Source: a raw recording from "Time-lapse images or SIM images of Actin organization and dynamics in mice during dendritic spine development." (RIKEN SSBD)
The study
Dissociated mouse hippocampal neurons co-express Lifeact-EGFP (F-actin probe) and tagRFP-tagged VASP, an actin regulator, or a deletion or mutant construct. They are filmed before, during and after transient latrunculin A, which sequesters actin monomers. There is one recording for each of five constructs; unmutated VASP is the reference. It also received the drug, and there is no untreated movie.

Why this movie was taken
It is the recording for ΔEVH1, VASP lacking its EVH1 domain. Four panels show the same field of dendrites: top left, Lifeact-EGFP; top right, tagRFP-ΔEVH1; bottom left, an unidentified label, probably a cell-filling volume marker; bottom right, merge of Lifeact (green) and construct (magenta), overlap white. Channel identities are inferred. Each panel is 82 µm wide (0.16 µm per pixel). There are 47 frames at a listed 61.0 s, nominally 0 to 47 min; real spacing and pauses are unverified. Drug dose, addition and washout times and culture age are unknown. Single plane or projection is unknown. Contrast is fixed per channel, so brightness cannot be compared between panels; there is no bleach correction. Thin black margins probably come from drift alignment.

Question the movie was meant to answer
How, if at all, do F-actin and ΔEVH1 in dendritic spines change before, during and after transient latrunculin A?

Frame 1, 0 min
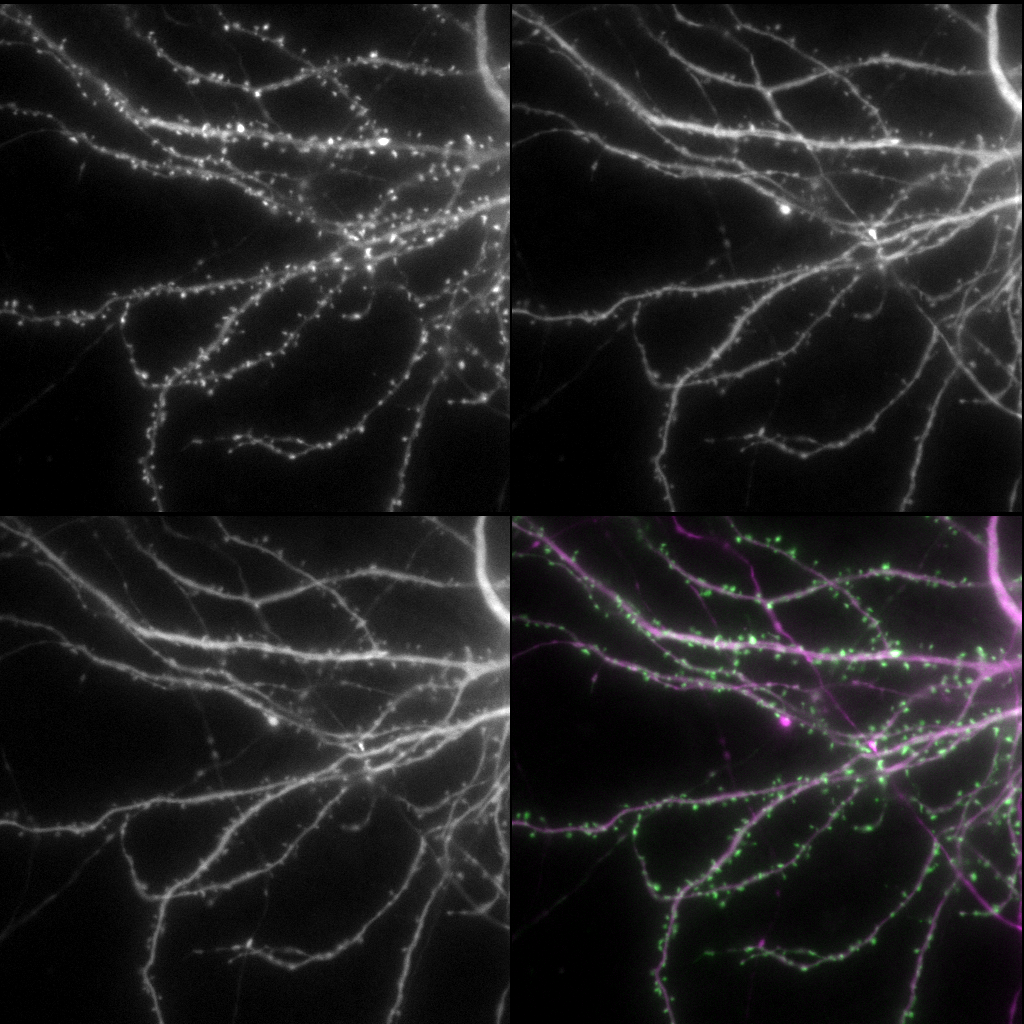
These hippocampal dendrites carry many spines, the small protrusions that receive most excitatory synapses, and each spine is held in shape by a dense actin network. In other studies most of that actin turns over within about a minute, as filaments add monomers at one end and lose them at the other. Latrunculin A sequesters monomers, so it should drain filaments at a rate set by their own disassembly, and washout should allow regrowth. VASP promotes filament elongation. Its EVH1 domain docks it onto proline-rich partners, while its EVH2 domain binds actin and forms tetramers. ΔEVH1 therefore tests whether VASP without that docking site still follows spine actin.

The arbor looks intact and probably undrugged, although the time of addition is unknown. Lifeact concentrates in bright puncta lining nearly every dendrite, over dimmer shafts, so F-actin is strongly enriched in spines. ΔEVH1 instead fills the shafts smoothly, with only faint spine heads, much like the probable volume marker, and the merge shows Lifeact-dominated spines on construct-rich shafts. This suggests that ΔEVH1 is largely diffuse and little enriched on spine actin, though weak binding cannot be excluded. A smooth, thin process with construct but little Lifeact crosses the dendrites and may be an axon.

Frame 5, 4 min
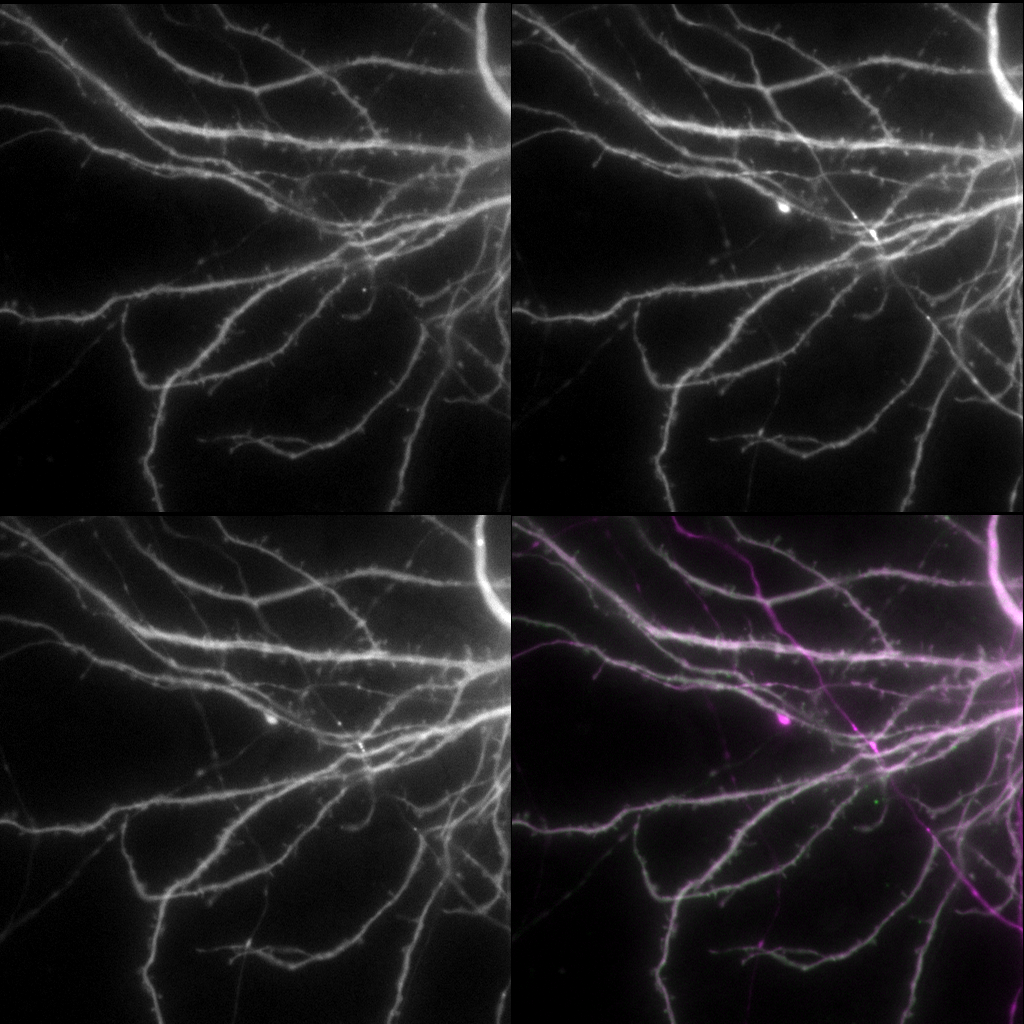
Latrunculin A has almost certainly taken effect. Spine F-actin holds steady through 2 min and is already slipping at 3 min, when Lifeact in heads, relative to the volume marker, has lost about a quarter of its excess over shafts; by 4 min it has left virtually every spine head. Lifeact still fills the shafts smoothly, and the dendrites stay sharp in all channels, so bleaching or defocus cannot explain the loss. Spine filaments probably kept disassembling while sequestered monomers could not replace them, and the freed probe spread through the cytoplasm. A loss spread over about two nominal minutes fits fast turnover and suggests the drug arrived near 3 min, but an unrecorded pause for drug addition could hide a slower decline.

Many spines persist as short, faint stubs in the construct and probable volume channels, so losing most of their F-actin has not erased the protrusions. Volume signal at the former heads does fall by roughly 15%, so they probably shrink or shift a little. ΔEVH1 keeps its shaft-filling pattern and shows no comparable exit: its slight excess over volume in heads falls only from about 1.09 to 1.04. That supports a largely diffuse protein, and Lifeact now resembles it, turning the dendrites nearly white in the merge.

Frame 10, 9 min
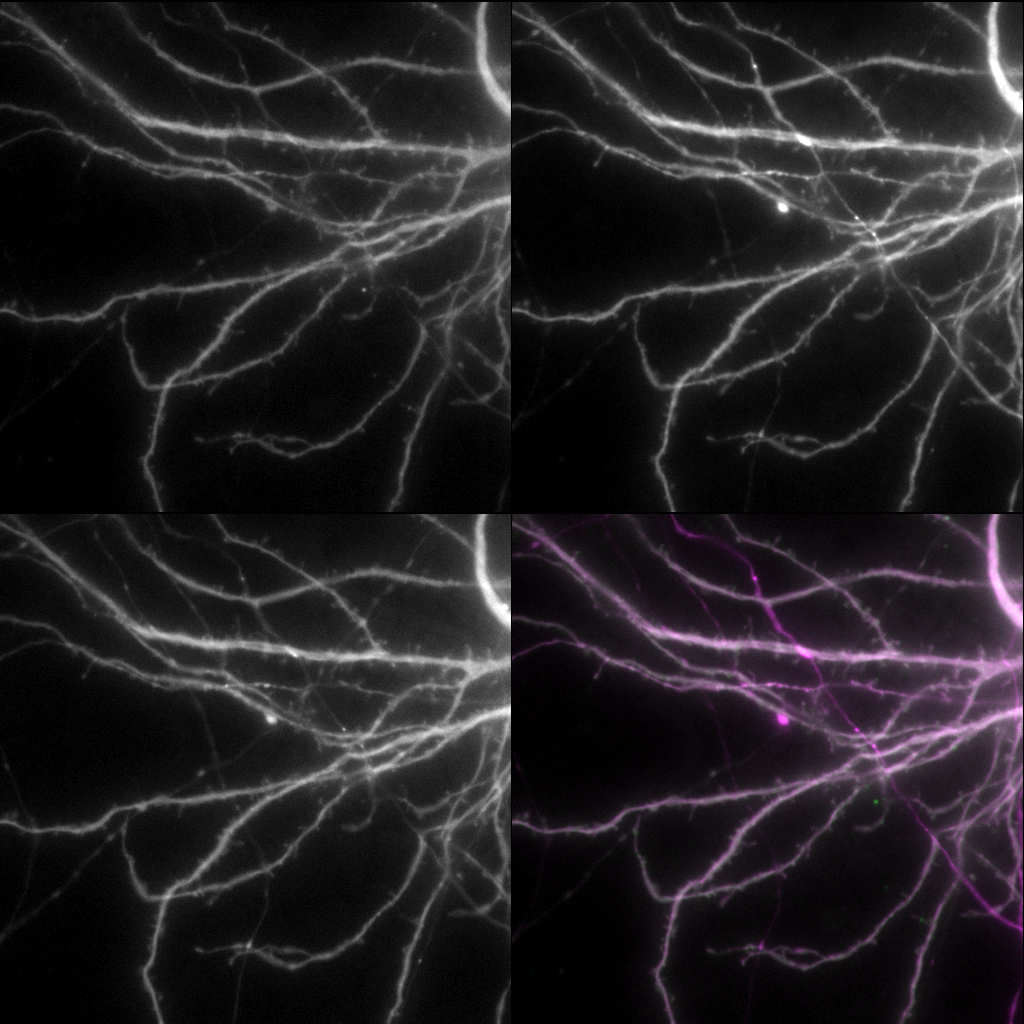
The neurons now sit in a drug-held, low F-actin state. After the abrupt loss, Lifeact in spine heads relative to the volume marker stays flat from 4 to 9 min, at about 1.07 against 2.1 to 2.2 at baseline, and no spine head refills. Spines in other work hold a slower filament pool that turns over in about 17 min [PMC4122166]; little such residue is visible here, so nearly all spine filaments seem to be gone already by 4 min. Lifeact dims by under a tenth in shafts and stubs together, tipping the merge toward ΔEVH1, which bleaching could explain.

Many spine stubs keep their positions in all channels, so over these five minutes the membrane, adhesion or postsynaptic scaffold probably holds the protrusions without most of their actin. ΔEVH1 still fills shafts and stubs much like the probable volume marker.

The axon-like processes remain active: ΔEVH1-rich swellings fade at one dendrite crossing and brighten at others, some visibly in the volume channel too. This suggests moving cargo or cytoplasm, perhaps microtubule-based, rather than actin recruitment.

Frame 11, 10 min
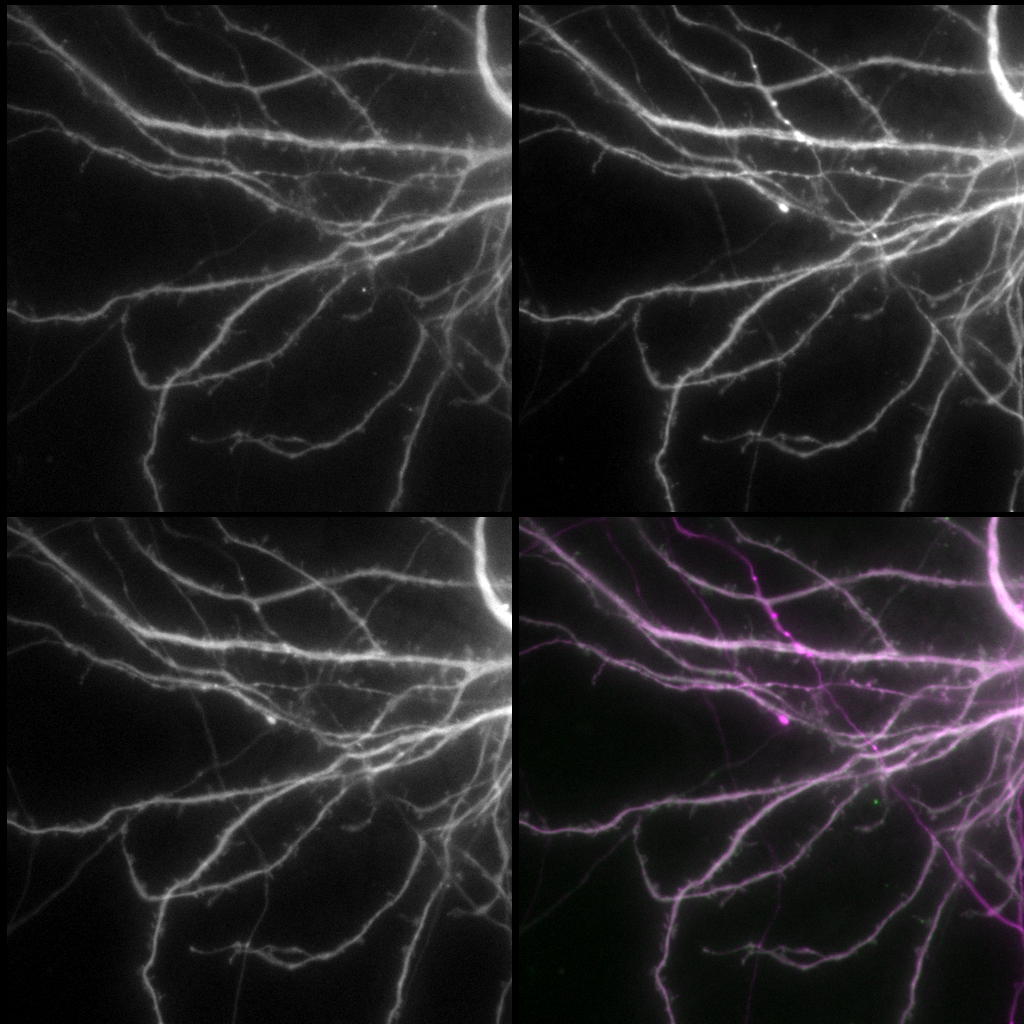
Spine F-actin remains collapsed. Lifeact still fills shafts and stubs evenly, and no set of spine heads refills, so regrowth has not visibly begun. A few stubs look slightly crisper, but they do so in the construct and volume channels too, which points to focus rather than new filaments. The field jumps and the Lifeact background rises slightly, which may mark a solution exchange, perhaps washout. If so, monomers are only starting to be released, and this frame is the starting point for recovery.

The stubs keep their places along the dendrites, extending the evidence that protrusions outlast most of their actin. ΔEVH1 still follows the probable volume marker in dendrites.

In the axon-like processes, ΔEVH1-rich swellings rearrange: several beads now line up just before one dendrite crossing, while bright spots along another thin process fade. Axonal cargo or cytoplasm is probably still moving despite the drug, although a hidden pause would make its speed unreliable.

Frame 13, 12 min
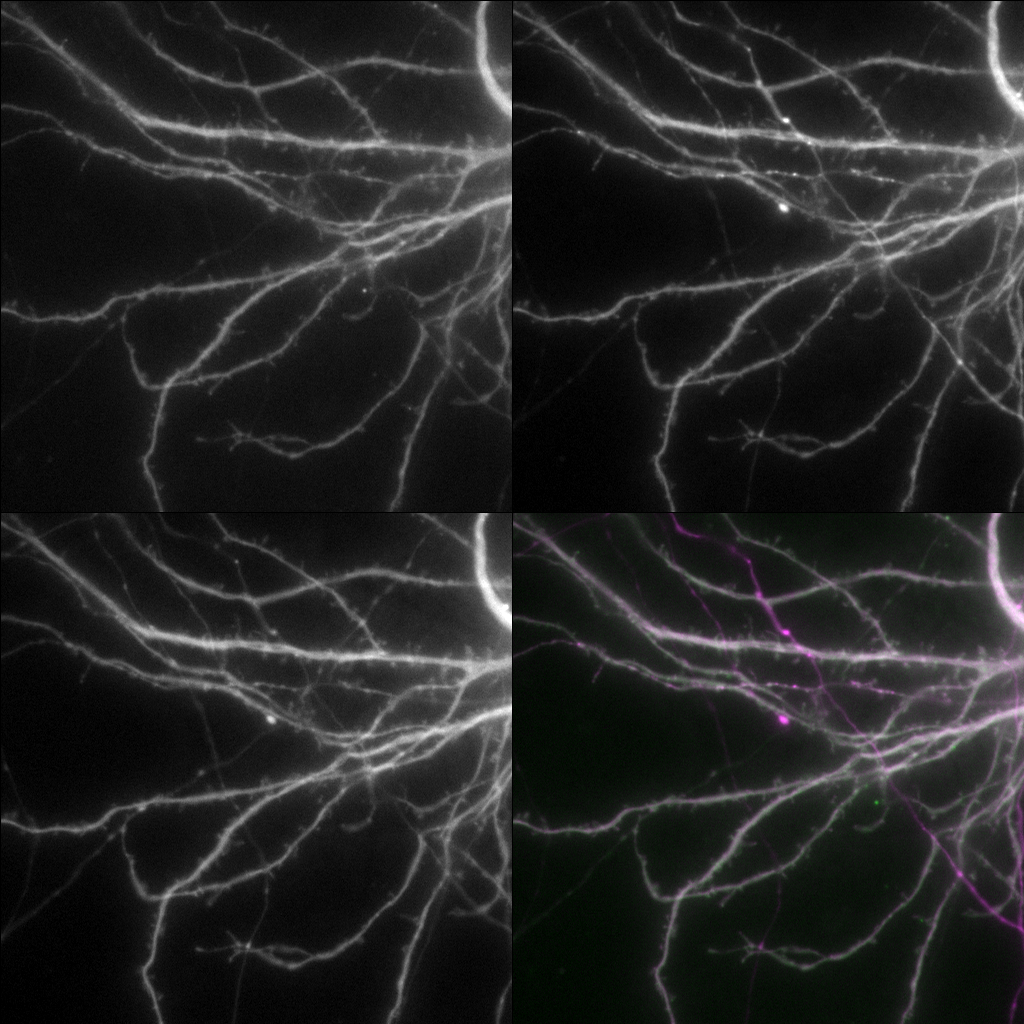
Spine F-actin remains low, with at most the first hint of regrowth. A few small Lifeact-rich points appear along thin dendrite edges by 12 min, as they might if washout is freeing monomers to nucleate or extend filaments in spines. Across many spines Lifeact relative to volume has risen by only a few percent, and most heads have not refilled.

ΔEVH1 dims by about a fifth along the dendrites since 10 min, shifting the merge toward neutral. The volume marker does not dim, so focus is not the cause, and in other recordings of the set the tagged constructs dim at about the same stage, so this is probably the fluorophore or imaging rather than the construct leaving actin. Spine heads dim less than shafts, the first sign that ΔEVH1 may be slightly retained in them.

One dendrite tip puts out a fine process about 2.5 µm long between 10 and 11 min, in all three channels. Its neighbours stay sharp, so a new or repositioned protrusion is likelier than a focus change, although spine F-actin is still low.

In the axon-like process, the beads before the dendrite crossing disperse, leaving one prominent swelling, while another appears farther along, so probable transport continues while spine actin remains low.

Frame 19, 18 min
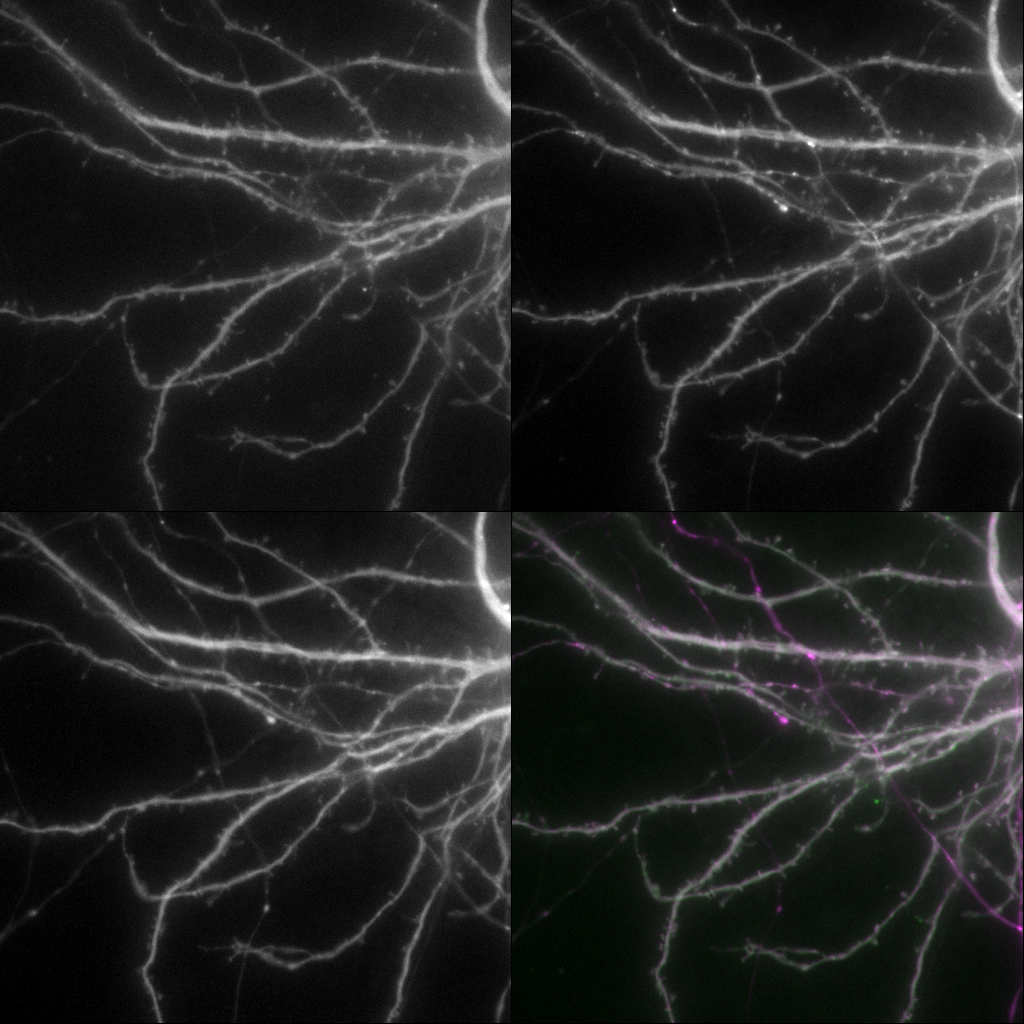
Spine F-actin has begun a slow, partial recovery. From about 13 min small Lifeact-rich heads stand out along many dendrites, and by 18 min Lifeact relative to volume has regained about a sixth of what was lost, so the heads remain well short of baseline. If the drug has been washed out, released monomers would let surviving or new filaments extend. This gradual return contrasts with the abrupt loss. The volume signal in the heads has not risen, so neither better focus nor refilling of spine volume explains it.

ΔEVH1 now picks out spine heads more than the volume marker does: its head-to-shaft ratio relative to volume rises from about 1.02 at 10 min to 1.2, in most spines. The construct therefore becomes weakly enriched without its EVH1 domain and while most F-actin is still missing. Its retained EVH2 domain could be binding new filaments or monomer-rich sites of assembly, but that is a guess.

The fine process at the dendrite tip swells briefly at about 16 min and shortens, while the tip itself opens into a small loop, suggesting membrane remodelling before actin has returned.

In the axon-like process, ΔEVH1-rich beads keep appearing and vanishing on both sides of the dendrite crossings, suggesting transport, although one-minute sampling cannot link them or give a direction.

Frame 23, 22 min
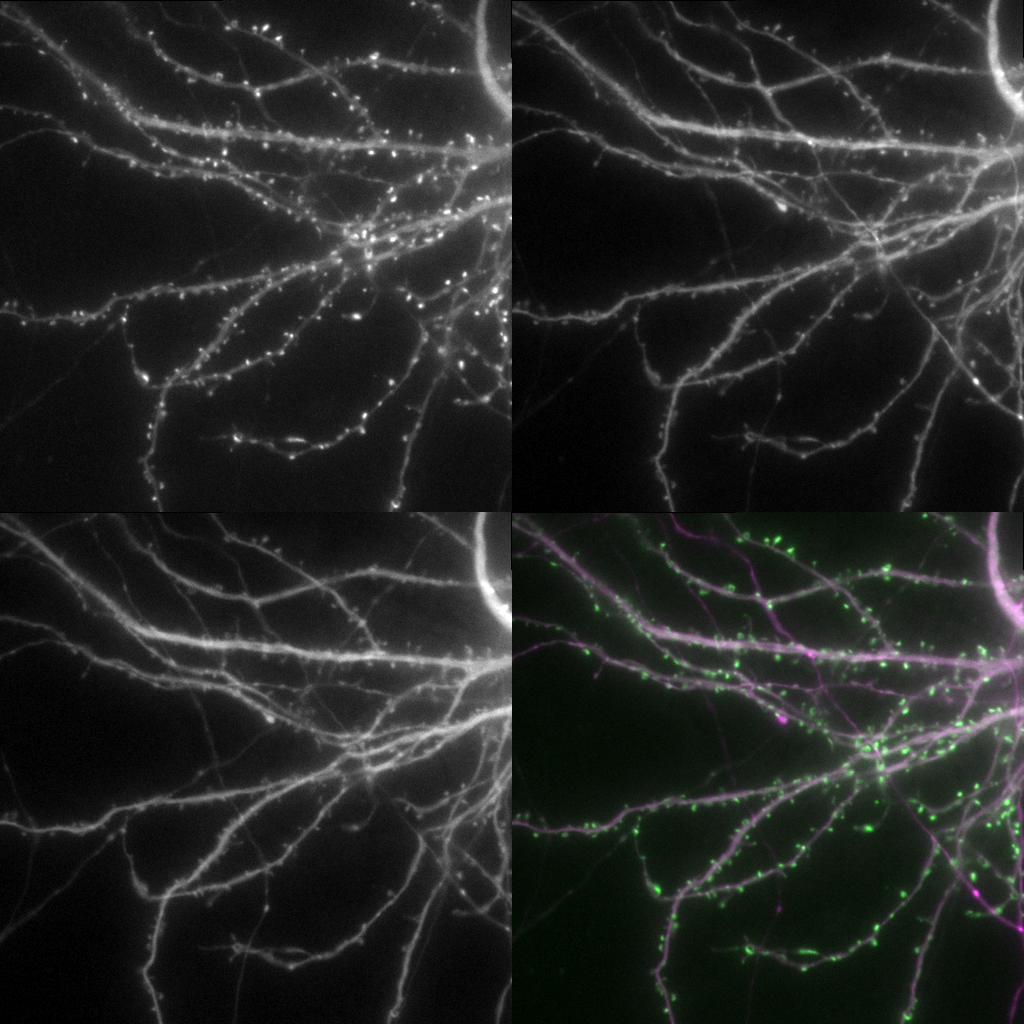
Spine F-actin now regrows fast and across the whole arbor. After the slow early rise, heads strengthen at 20 min, and by 21 to 22 min bright puncta stud nearly every dendrite; Lifeact relative to volume climbs from about 1.3 to 2.05, close to baseline, within three nominal minutes. The solution was probably exchanged near 10 min, where the field jumped and the background rose, as also happens at that point in the sister recordings. Residual drug may then have cleared slowly until free monomers again outnumbered sequestered ones, after which filaments could elongate quickly.

Many puncta form at existing stubs, so the retained protrusions probably act as ready sites for assembly, and the heads regain volume as actin returns. At one dendrite tip Lifeact brightens first along one side of the small loop, so regrowth is not strictly confined to spines.

ΔEVH1 does not rise with this burst. Its weak enrichment over volume peaks at 20 min, about 1.26, then falls to 1.17 by 22 min while F-actin surges, so the construct's heads brighten only as spine volume refills. The merge returns to Lifeact-rich spines on construct-rich shafts. The weak enrichment thus accompanies the start of regrowth rather than the amount of actin, although endogenous VASP family proteins may support this recovery.

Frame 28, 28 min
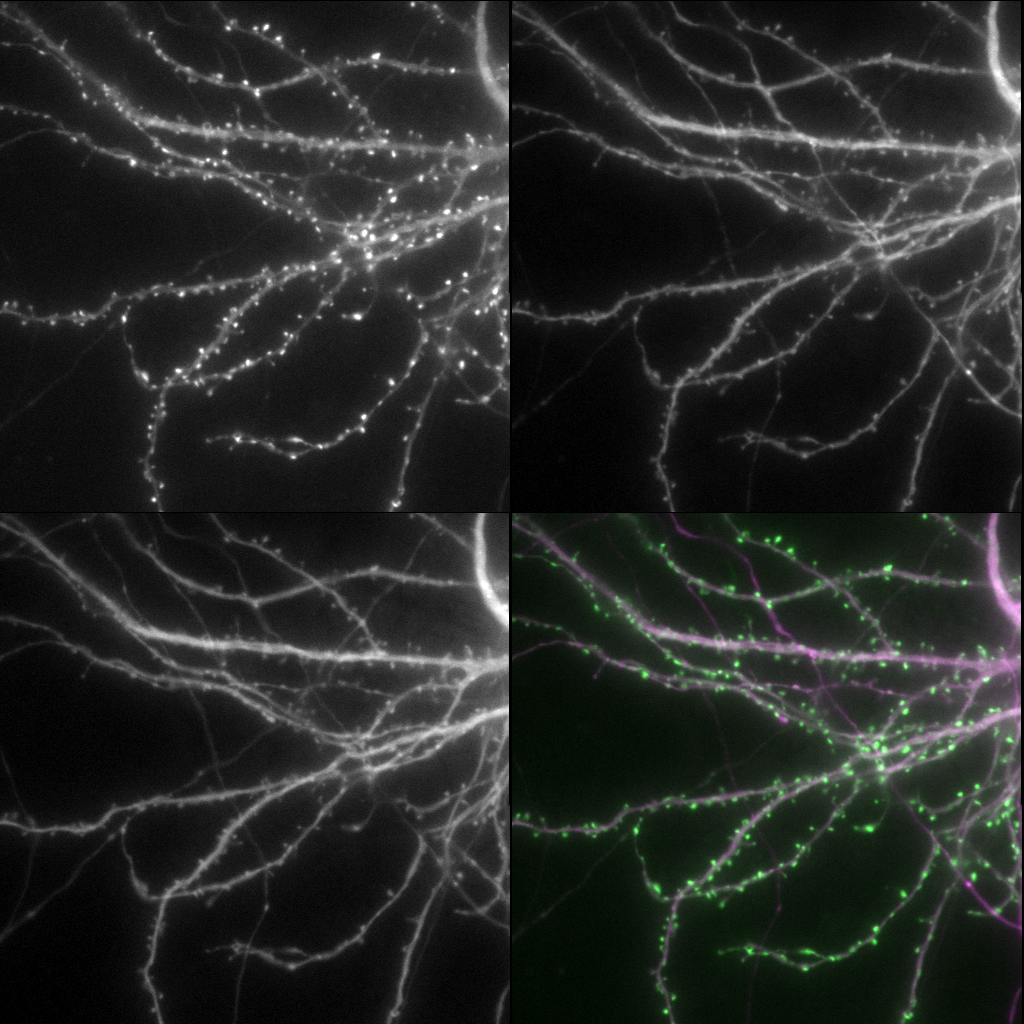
Spine F-actin recovery moves from its fast phase into slower consolidation. Most heads that refilled by 22 min stay bright at the same sites through 28 min, while additional or stronger Lifeact puncta fill in along the lower dendrites. Lifeact relative to volume reaches a ceiling near 24 min and then holds, so assembly and disassembly are probably approaching balance again as residual drug leaves. That ceiling is about the baseline value, so spines on average regain their original F-actin density, and head volume returns to baseline too. Positions match the retained stubs, supporting reuse of existing spines.

At one dendrite tip, small Lifeact-rich points now extend along a fine process already visible in the other channels at 22 min, so actin is probably reassembling there too.

ΔEVH1 still fills shafts and shows only modest spine heads. Its excess over the volume marker settles at about 1.13, down from the peak at 20 min and only slightly above baseline, so six more minutes of recovered actin recruit no more of it. A ΔEVH1-rich dendritic swelling fades, also in the volume channel, suggesting cytoplasm redistributing rather than construct leaving actin.

